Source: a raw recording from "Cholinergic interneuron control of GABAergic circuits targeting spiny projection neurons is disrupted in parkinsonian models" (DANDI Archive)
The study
The authors ask how cholinergic interneurons, which release acetylcholine in the striatum, act on GABAergic interneurons that regulate spiny projection neurons, comparing control mice with Parkinson's disease models.

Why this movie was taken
It is one of many repeated trials collected to measure acetylcholine signals around electrical stimulation in control and model mice; it was not chosen for what it shows and may be uneventful. This is a control male C57BL/6 mouse (mouse 1, slice 1, field 2, trial 2). A live 280 µm sagittal slice expresses GRAB-ACh3.0, a membrane sensor that brightens when it binds extracellular acetylcholine, imaged by two-photon at 920 nm. Left: fluorescence, fixed contrast. Right: dF/F against the 3 s before the pulse, black -20% to white +150%. The field is a disc 50 µm across (0.13 µm per raw pixel, enlarged 3x); black corners and central dot are unscanned. 240 frames cover 0 to 12.28 s, about 19.5 per second. One pulse is logged at 4.95 s, from a bipolar electrode outside the field. Frames are smoothed in time (1-2-1 over 3 frames) and space; fine flicker is photon noise. Motion and bleaching are uncorrected; the last raw frames are omitted. Any drug in this trial is not stated here.

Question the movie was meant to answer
Does the sensor signal change around the pulse and, if so, when, where and for how long?

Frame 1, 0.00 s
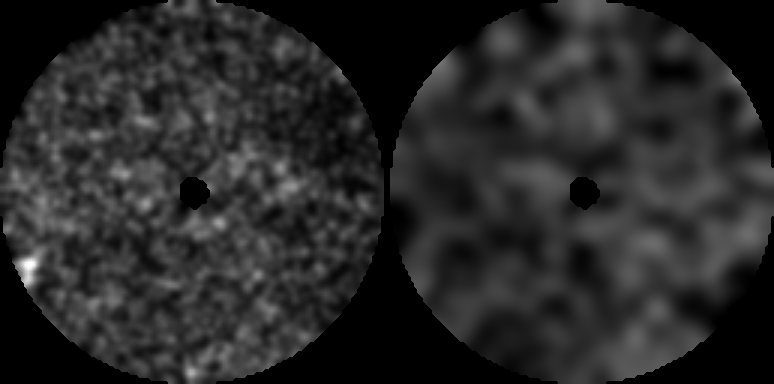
The tissue is striatal neuropil, a tangle of dendrites and axons whose membranes carry GRAB-ACh3.0, a sensor built on a muscarinic receptor. Cholinergic interneurons are only about 1% of striatal neurons, but one axon can span a third of the striatum with release sites every few micrometres (PMC9142149), so most points lie close to a source. From other work, many of these cells fire spontaneously even in slices, acetylcholinesterase destroys what they release, and muscarinic autoreceptors restrain further release. A model predicts brief, large transients beside a release site but clearance over hundreds of milliseconds a few micrometres away (PMC8878708). The acetylcholine acts on nicotinic receptors of GABAergic interneurons, which in turn inhibit spiny projection neurons. The single pulse should excite cholinergic axons directly and test how much they release, how widely it spreads and how fast it clears; the sensor's own unbinding may slow the apparent decay.

At this moment, almost 5 s before the pulse, the slice is unstimulated. The sensor is dim and finely mottled across the neuropil, with a darker patch that could be an unlabelled soma or sparse expression, and one bright spot at the edge, perhaps a strongly expressing process or debris. The dF/F map is patchy but sits about 12% above the later reference on average. Tonic acetylcholine may be present, but its absolute level cannot be read here.

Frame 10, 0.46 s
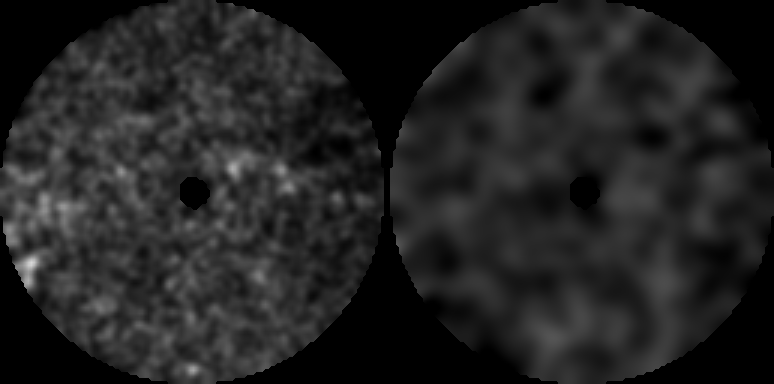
The unstimulated neuropil shows no discrete acetylcholine release over this half second. The dF/F patches change place from frame to frame without growing, spreading or recurring at one site, as photon noise would. Spontaneous firing of cholinergic axons could continue beneath this, but brief, local release cleared by acetylcholinesterase might be too small to see in a single trial.

The dim patch and the brighter neuropil beside it persist, so they probably reflect where membrane and sensor lie rather than momentary transmitter; that fits the unlabelled soma or sparse expression suggested earlier. The whole field does fade, from about 12 to 14% above the later reference to about 5%. Other control fields also begin some 5 to 10% high and fade in the same way, so early bleaching or another effect of starting to scan is the likelier cause. The edge spot neither moves nor softens measurably, which argues against a focus shift. A slow fall in tonic acetylcholine cannot be excluded.

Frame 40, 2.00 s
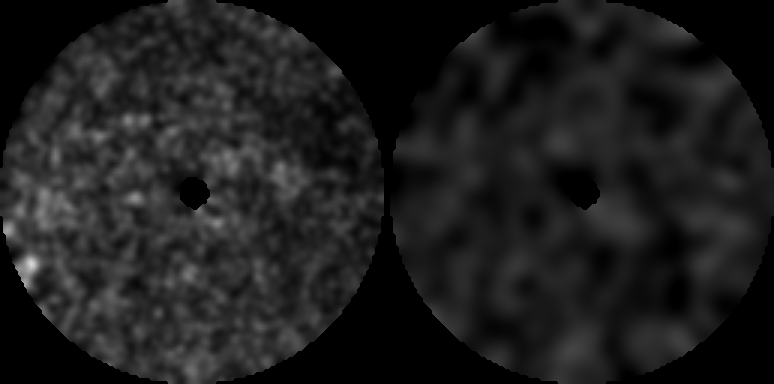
The neuropil stays at its unstimulated baseline, with no resolvable acetylcholine release over these 1.5 s. Weak dF/F patches appear beside the dim region and elsewhere, but each is gone or rearranged about a quarter of a second later, and none grows or spreads outward as transmitter from an active site might. If cholinergic interneurons are firing spontaneously, their axons are not releasing in a burst synchronous enough to lift the sensor across this 50 µm field. Asynchronous release at scattered sites could still maintain a low tonic level that this measurement cannot show.

The dim region, the brighter neuropil beside it and the edge spot hold their places, so the tissue is steady. The early field-wide fade has slowed, from about 5% above reference to within a few percent of it, as bleaching that settles would do more readily than falling acetylcholine. The 3 s reference period begins about now, so its quietness matters for judging the pulse.

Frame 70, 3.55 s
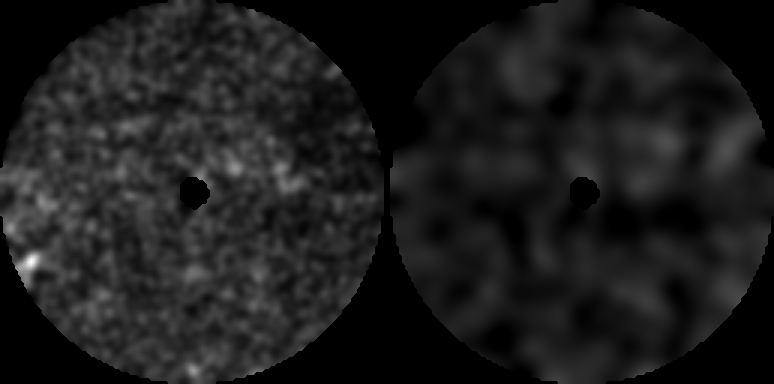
The striatal neuropil is still at rest, with no acetylcholine release that can be told from noise, now about halfway through the 3 s reference period. The strongest dF/F patches lie in and beside the dim region over the last half second, but they change shape and place within a quarter of a second and are matched by equally dark neighbours. Few sensor molecules there mean few photons, so the ratio fluctuates more; that is a likelier cause than a local burst from a cholinergic axon, though one small release event could look similar in a single trial.

The bright spot at the edge persists in fluorescence without standing out in dF/F, so it is a stable structure rather than a site of ongoing transmitter change. The reference therefore seems free of any large spontaneous, synchronous release. Because dF/F is scaled to this same period, it cannot reveal a steady acetylcholine tone.

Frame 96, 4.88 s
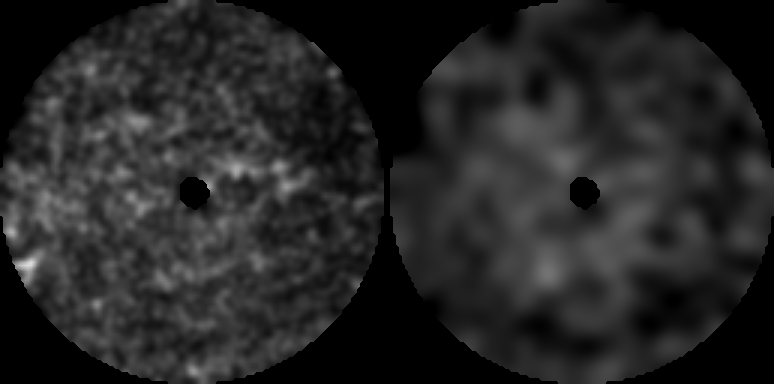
The neuropil stays at rest until about 4.8 s, with shifting noise patches and a field average wandering by only a few percent. At 4.88 s, GRAB-ACh3.0 then brightens modestly across much of the central field. The patches now join into a broad rise of about 20%, while the outer rim stays near reference, rather than spreading from one site. That is the pattern expected if many cholinergic axons release together.

The frame is labelled about 70 ms before the logged pulse, but smoothing mixes in the next raw frame, whose scan could span the pulse. The likeliest reading is therefore the leading edge of evoked release, appearing early, rather than axons firing ahead of the stimulus. Spontaneous synchronous release is possible but would be a coincidence. The tissue shows no measurable sideways shift that could explain the rise. With only one raised frame, the patchiness cannot map release sites; a larger, sustained rise next would support evoked acetylcholine.

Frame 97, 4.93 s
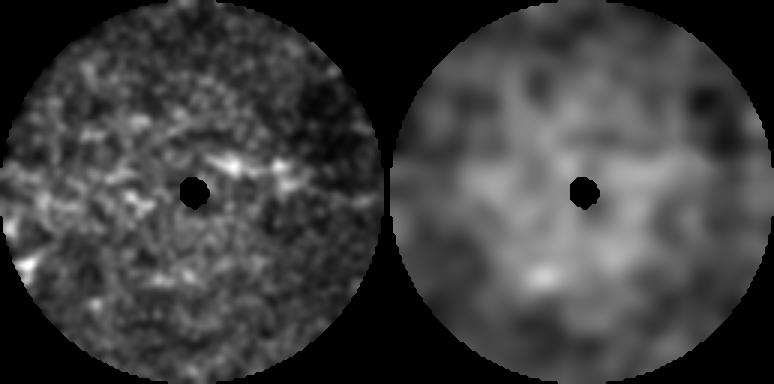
Acetylcholine is now rising across the whole neuropil, as expected if the pulse has fired many cholinergic axons nearly together. GRAB-ACh3.0 climbs to roughly 45 to 85% above reference through the central field and about 10 to 40% over much of the rim, with no front travelling from one source. The centre's roughly threefold step since the last frame is what the time smoothing would make of one abrupt onset at the pulse, which supports evoked release over spontaneous firing.

The neuropil strands beside the centre brighten in raw fluorescence too, and the dim region responds least, consistent with an unlabelled soma. One patch stays strongest in both frames, possibly a dense cluster of release sites, but these frames share raw data. The weaker rim may mean less release, or that it was scanned at a different moment from the centre.

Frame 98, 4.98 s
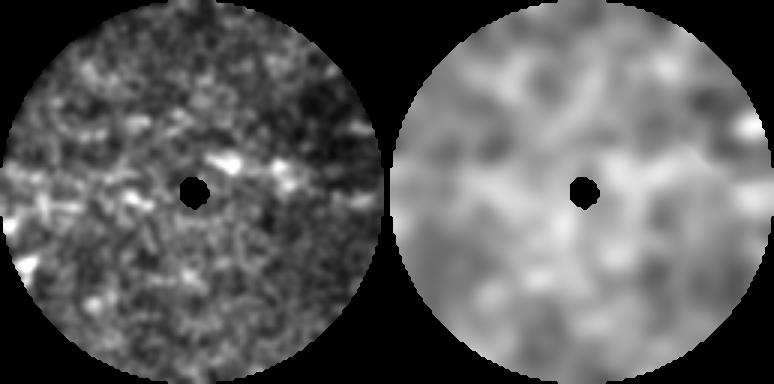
Acetylcholine is still climbing on the sensor, and the response now fills the whole neuropil. GRAB-ACh3.0 reaches roughly 70 to 115% above reference in the centre, while most of the rim jumps from about 10 to 40% to about 55 to 90%, nearly catching up. That late catch-up favours the scan-timing explanation I offered for the weaker rim: the scan probably passed the rim before the pulse and the centre after it. Other control fields with a strong response show the same centre-first onset, although their release sites must differ. Slower release or outward diffusion is less likely, since the rim rises on all sides, including far from the strongest patches. Dense cholinergic axons firing together would produce this nearly uniform rise; sensor binding and time smoothing probably stretch it over several frames.

The dim region still lags, at about 55% against about 75% elsewhere at the same distance from the centre, as an unlabelled soma with little responsive membrane might. A process at its outer edge brightens to about 150%. The patch that led before is no longer strongest, which weakens the idea of a release cluster there.

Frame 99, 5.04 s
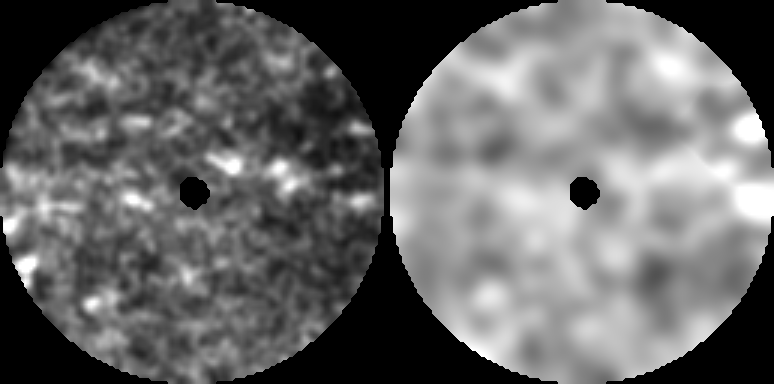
Acetylcholine's effect on the sensor is levelling off in the centre, about 90 ms after the logged pulse, while the rim finishes rising. GRAB-ACh3.0 holds near 70 to 120% above reference through the central neuropil, and the rim climbs to the same range; the field average reaches about 94%. With centre and rim now matched, the evoked signal looks field-wide, which further supports scan timing over outward diffusion. The steep phase is ending, as expected if one pulse triggers one brief volley. Release has probably stopped, and acetylcholinesterase is presumably already removing free transmitter while sensor-bound acetylcholine helps sustain the signal.

The dim region rises from about 55 to roughly 85%, close to neuropil at the same distance from the centre, so much of its lag was probably timing too, not just scarce membrane. Processes at its outer edge brighten in raw fluorescence and now reach the map's 150% ceiling. The outermost two also gain more fluorescence in absolute terms than the average neuropil, so a low baseline alone does not explain them.

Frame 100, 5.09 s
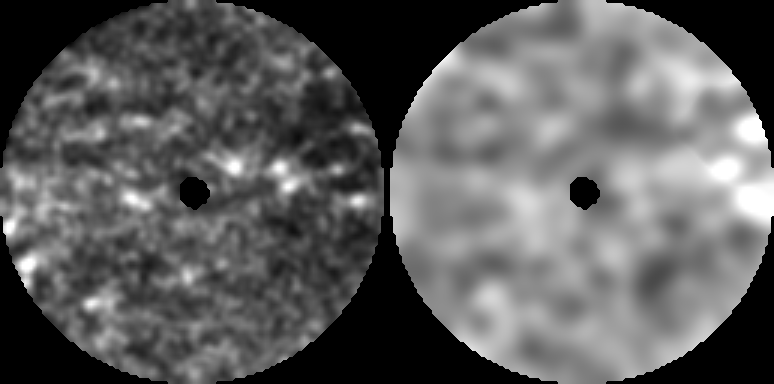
Acetylcholine's effect on the sensor has just passed its peak, about 140 ms after the logged pulse. GRAB-ACh3.0 slips from a field average of about 94% above reference to about 81%, with most neuropil between 60 and 105%. The fall is small, but it spans centre and rim together, unlike the local flicker at rest. One brief volley would do this: release stops, free transmitter is hydrolysed and diffuses away, and bound sensor begins to let go. The decline is gentler than the rise, but the movie cannot say how much of its pace comes from acetylcholine clearance and how much from sensor unbinding. In other striatal slices, inhibiting acetylcholinesterase lengthens the GRAB-ACh3.0 decay after one pulse (PMC13449880), so the enzyme can shape it.

No part of the field shows a second release or an outward front. The dim region has caught up, at about 80%; the least responsive site is instead a patch of well-labelled neuropil about 15 µm from the centre, near 35%. Three processes at the dim region's outer edge now reach the 150% ceiling, and their persistence makes noise alone unlikely.

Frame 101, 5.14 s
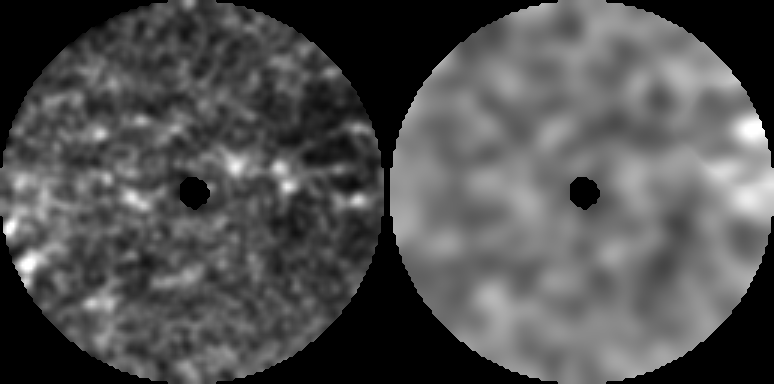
Acetylcholine's effect on the sensor is now clearly receding, about 190 ms after the logged pulse, which confirms that the peak has passed. GRAB-ACh3.0 falls from about 60 to 105% above reference to roughly 45 to 85%, in centre and rim alike. The stronger and weaker patches mostly keep their places while fading together, though shared raw data in the time smoothing helps preserve that pattern. No side of the field clears first, so removal is probably local throughout the neuropil, as expected of widely distributed acetylcholinesterase, with sensor unbinding shaping the visible pace. Diffusion out of the imaged plane could contribute.

The processes at the outer edge of the dim region join the decline: two drop below the 150% ceiling and one still reaches it. Their fall alongside the neuropil suggests that they carry the same evoked response at a larger size, rather than separate, prolonged release. There is no sign of a second volley.

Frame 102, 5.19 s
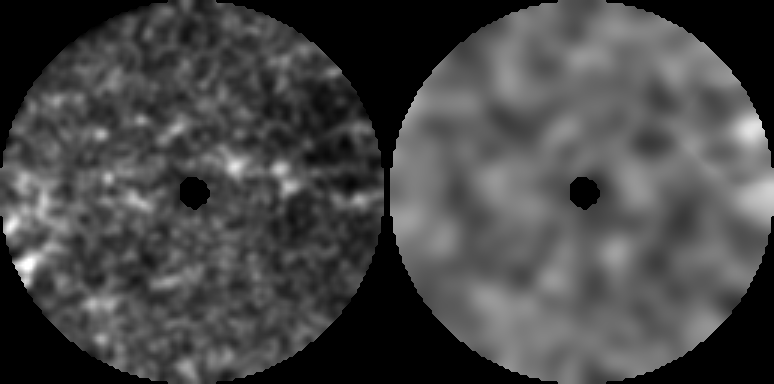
Acetylcholine's signal keeps fading across the whole neuropil, about 240 ms after the logged pulse. GRAB-ACh3.0 slips from about 45 to 85% above reference to roughly 30 to 70%, a smaller step than the one before. A slowing fall would result from sensor molecules releasing bound acetylcholine, from free transmitter being hydrolysed, or from both, and one step in a noisy trial cannot define the time course. Centre and rim still fade together, with no renewed release.

Of the three processes at the outer edge of the dim region, the innermost drops from roughly 110% to near the surrounding neuropil. The other two fall below the 150% ceiling but remain highest in the field. The innermost was therefore probably exaggerated by noise on its low baseline, whereas the other two seem to respond more strongly than their neighbours. Weak patches elsewhere also reshape, so they do not mark sites of faster clearance.

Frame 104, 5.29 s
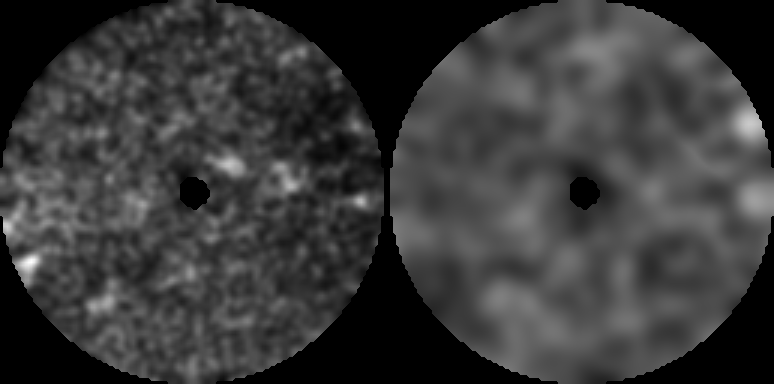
The neuropil is still shedding its acetylcholine signal, about 340 ms after the logged pulse. GRAB-ACh3.0 falls over 100 ms from about 30 to 70% above reference to roughly 20 to 50%, so just over a third of the peak response remains on average. Each step is smaller than the drop just after the peak, which supports the slowing decay suggested earlier. Continuing hydrolysis and sensor unbinding could both set this pace, and a little continuing release cannot be excluded; in a model, acetylcholine a few micrometres from its source clears over hundreds of milliseconds (PMC8878708).

Centre and rim decline together, and no second volley appears. The tissue beside the unscanned centre looks lowest, but few photons or scan effects there could mimic faster clearance. The two processes at the dim region's outer edge keep fading, to roughly 110% and 85%. Their decline with the neuropil again argues against prolonged local release. Their excess is also present in absolute fluorescence, so it probably reflects membrane that responds more strongly, or more local transmitter, rather than a low baseline alone.

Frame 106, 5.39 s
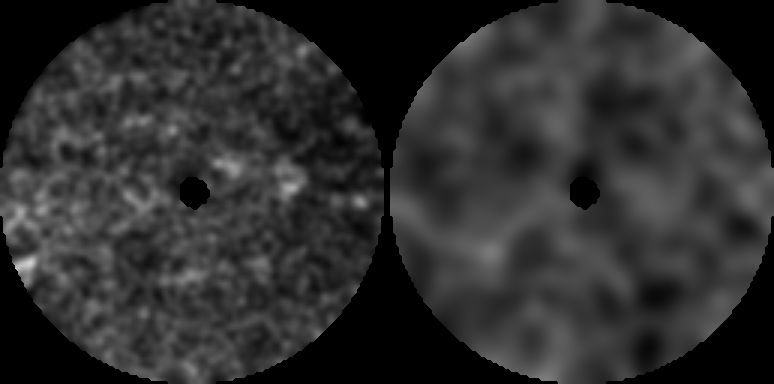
The neuropil has now lost most of its evoked acetylcholine signal, about 440 ms after the logged pulse. GRAB-ACh3.0 falls from about 20 to 50% above reference to roughly 5 to 35%, a little under a quarter of its peak on average, with a few patches close to the resting level. Those patches lie scattered among brighter neighbours, as expected when a shrinking response approaches photon noise, so they do not map faster clearance. The residual signal could be sensor still unbinding, lingering acetylcholine, or both.

The two processes at the dim region's outer edge drop fastest, from about 110% and 85% to roughly 40 to 50%, though they remain about twice their surroundings. Falling along with the neuropil argues further against prolonged local release and fits the same response at a larger size. The low zone around the unscanned centre partly fills in, so it too was probably not a site of faster clearance. No second volley appears.

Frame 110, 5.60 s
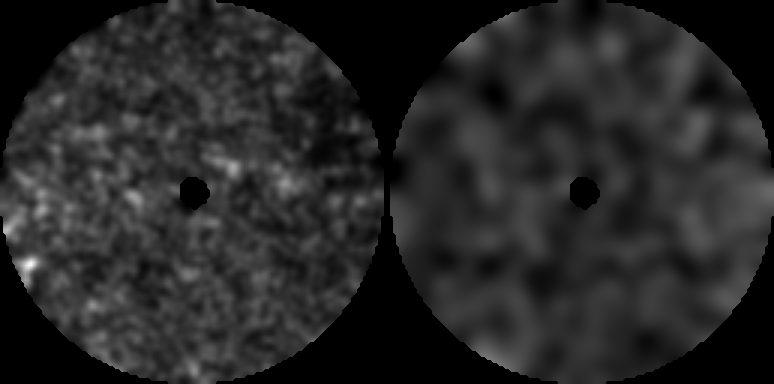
The neuropil is approaching its resting acetylcholine signal, about 650 ms after the logged pulse. GRAB-ACh3.0 slips over 200 ms from roughly 5 to 35% above reference to about 0 to 25%, so only some 10 to 15% of the response remains on average. The signal was at half its peak by about 265 ms after the pulse and near a quarter by 440 ms. This further slowing fits an exponential decay with a time constant near 0.24 s, as sensor unbinding or first-order clearance would each give.

A slightly stronger band beside the centre lasts about 150 ms, but it keeps changing shape and then dissolves. That suggests noise on a fading signal rather than a site of prolonged release. The processes at the dim region's outer edge are still roughly 25 to 35% above reference, the last visible trace of their larger response. No second volley appears, so axons show no detectable synchronous rebound firing so far.

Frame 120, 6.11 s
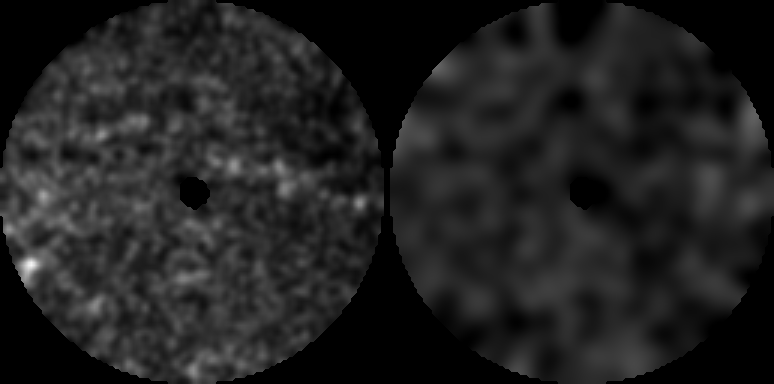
The neuropil has all but finished clearing its evoked acetylcholine signal, about 1.2 s after the logged pulse. GRAB-ACh3.0 slips over this half second from roughly 0 to 30% above reference to about -10 to 20%, averaging only slightly above rest. Most of that small fall comes early, and the rest is within the flicker, as expected at the end of a decaying tail. The single volley therefore produced a response lasting well under a second for the most part, with sensor unbinding probably making it look longer than the transmitter's own presence.

Dark and bright patches around the dim region swap places within 100 to 250 ms, so they fit photon noise where labelled membrane is sparse rather than local release or clearance. The neuropil shows neither a second volley nor a field-wide dip below reference. A post-stimulus pause in cholinergic firing could lower tonic acetylcholine, but a small dip would be hidden by noise and the remaining tail.

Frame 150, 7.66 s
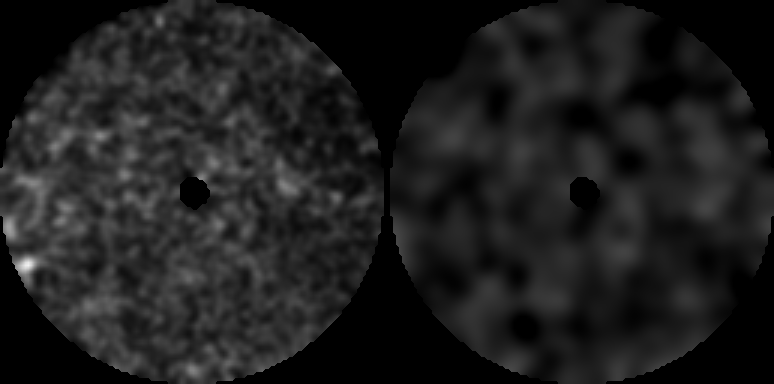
The neuropil has returned to its resting acetylcholine signal and stays there through 2.7 s after the pulse. GRAB-ACh3.0 hovers around reference, with patches of roughly -20 to +25% that rearrange between views about a quarter of a second apart. None recurs at one site or spreads, so this matches the flicker before the pulse. The axons' single volley has left no detectable lasting change in acetylcholine, and no later synchronous rebound release appears.

In other work, cholinergic interneurons often pause after a strong input, then fire again. A modest, asynchronous version of that could be hidden here, since the noise is large and slight bleaching would also pull the signal down. The dim region and edge spot hold their places, so the tissue has not shifted much, and the return to rest probably reflects real transmitter clearance and sensor unbinding rather than drift out of focus.

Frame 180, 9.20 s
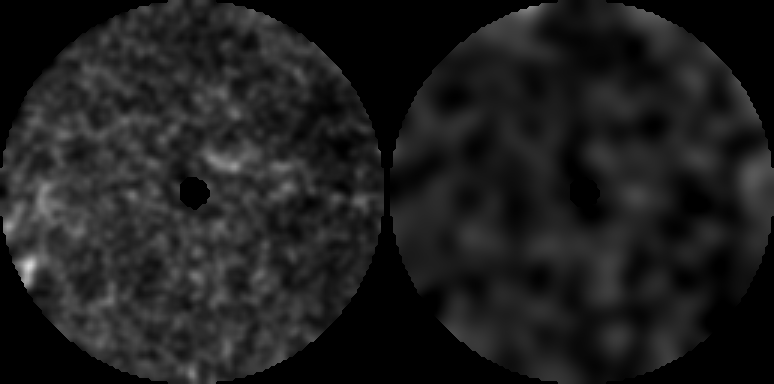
The neuropil remains at its resting acetylcholine signal through about 4.2 s after the pulse, with no second volley or delayed release. GRAB-ACh3.0 patches of roughly -20 to +30% keep rearranging within a quarter of a second, and even the strongest, near the dim region, is gone by the next view. That is the flicker seen before stimulation, so the cholinergic axons show no lasting, synchronous change in output after their single volley.

A short strand beside the centre stands out in raw fluorescence in several views, yet dF/F rises there by only about 10 to 15% at most, then drops to or below reference between views. It is therefore probably a well-labelled process already present in the reference, made clearer by noise, rather than a site of new release. The tissue shows no measurable sideways movement, so the edge spot's changing outline is noise as well. The field average stays within about 2% of reference, too small a change to separate bleaching from reduced acetylcholine tone.

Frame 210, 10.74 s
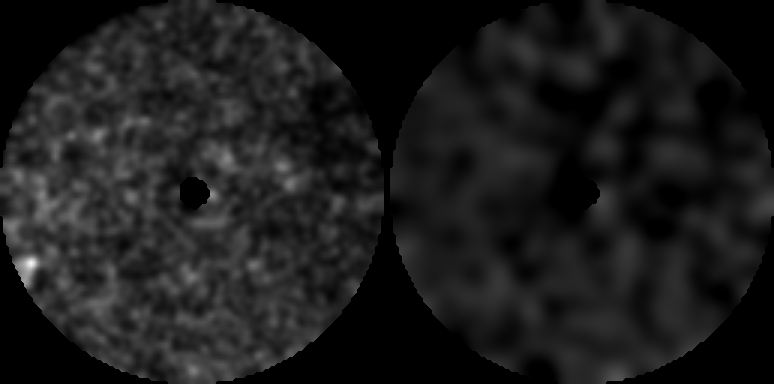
The neuropil remains at its resting acetylcholine signal through about 5.8 s after the pulse, with no delayed, field-wide release. GRAB-ACh3.0 still flickers around reference and its patches rearrange within a quarter of a second. The cholinergic axons therefore show no detectable synchronous rebound.

One site deserves more caution. Tissue near the rim, at the outer edge of the dim region, reaches roughly 30 to 40% above reference at 9.20 and 9.97 s, but is unremarkable at 9.71 and 10.22 s. Few photons return from this weakly labelled tissue, so noise is the likeliest cause. It is also near the processes that responded most strongly to the pulse, so a small spontaneous release cannot be excluded, but nothing spreads from it.

The strand beside the centre comes and goes in raw fluorescence without a lasting dF/F rise, which supports a stable, labelled process. The field average slips from about 1% to about 4% below reference over this interval. Other control fields recorded for as long sink by a similar amount, so bleaching is likelier than a small fall in acetylcholine tone.

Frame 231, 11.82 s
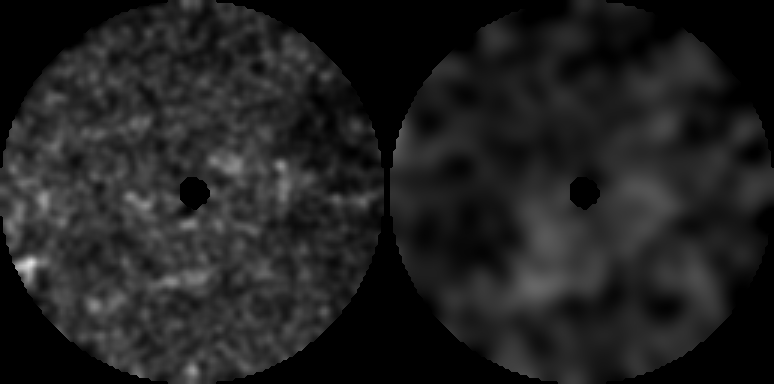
The neuropil stays at its resting acetylcholine signal until at least 11.71 s, with only shifting patches. By 11.82 s, about 6.9 s after the pulse, it may be releasing acetylcholine spontaneously. GRAB-ACh3.0 rises to roughly 20 to 45% above reference in a joined region some 20 µm across, beside and to one side of the centre, and the average within 12 µm of the centre climbs by about 14 percentage points. The rim rises too, by about 4 points. This central rise is about twice the largest seen elsewhere in the unstimulated parts of this trial, and resembles the first evoked frame; its strongest part lies about 2 µm from the patch that led the evoked onset.

One or a few cholinergic interneurons firing on their own could do this, since a single cell's axon branches densely. So long a delay makes rebound from the pulse unlikely. The central bias need not locate the source: if the scan reaches the centre last, as the evoked onset suggested, a wider release beginning mid-scan would look the same. The tissue does not shift measurably, so noise is the main alternative with one strongly raised frame. A decay over a few hundred milliseconds would support real release.

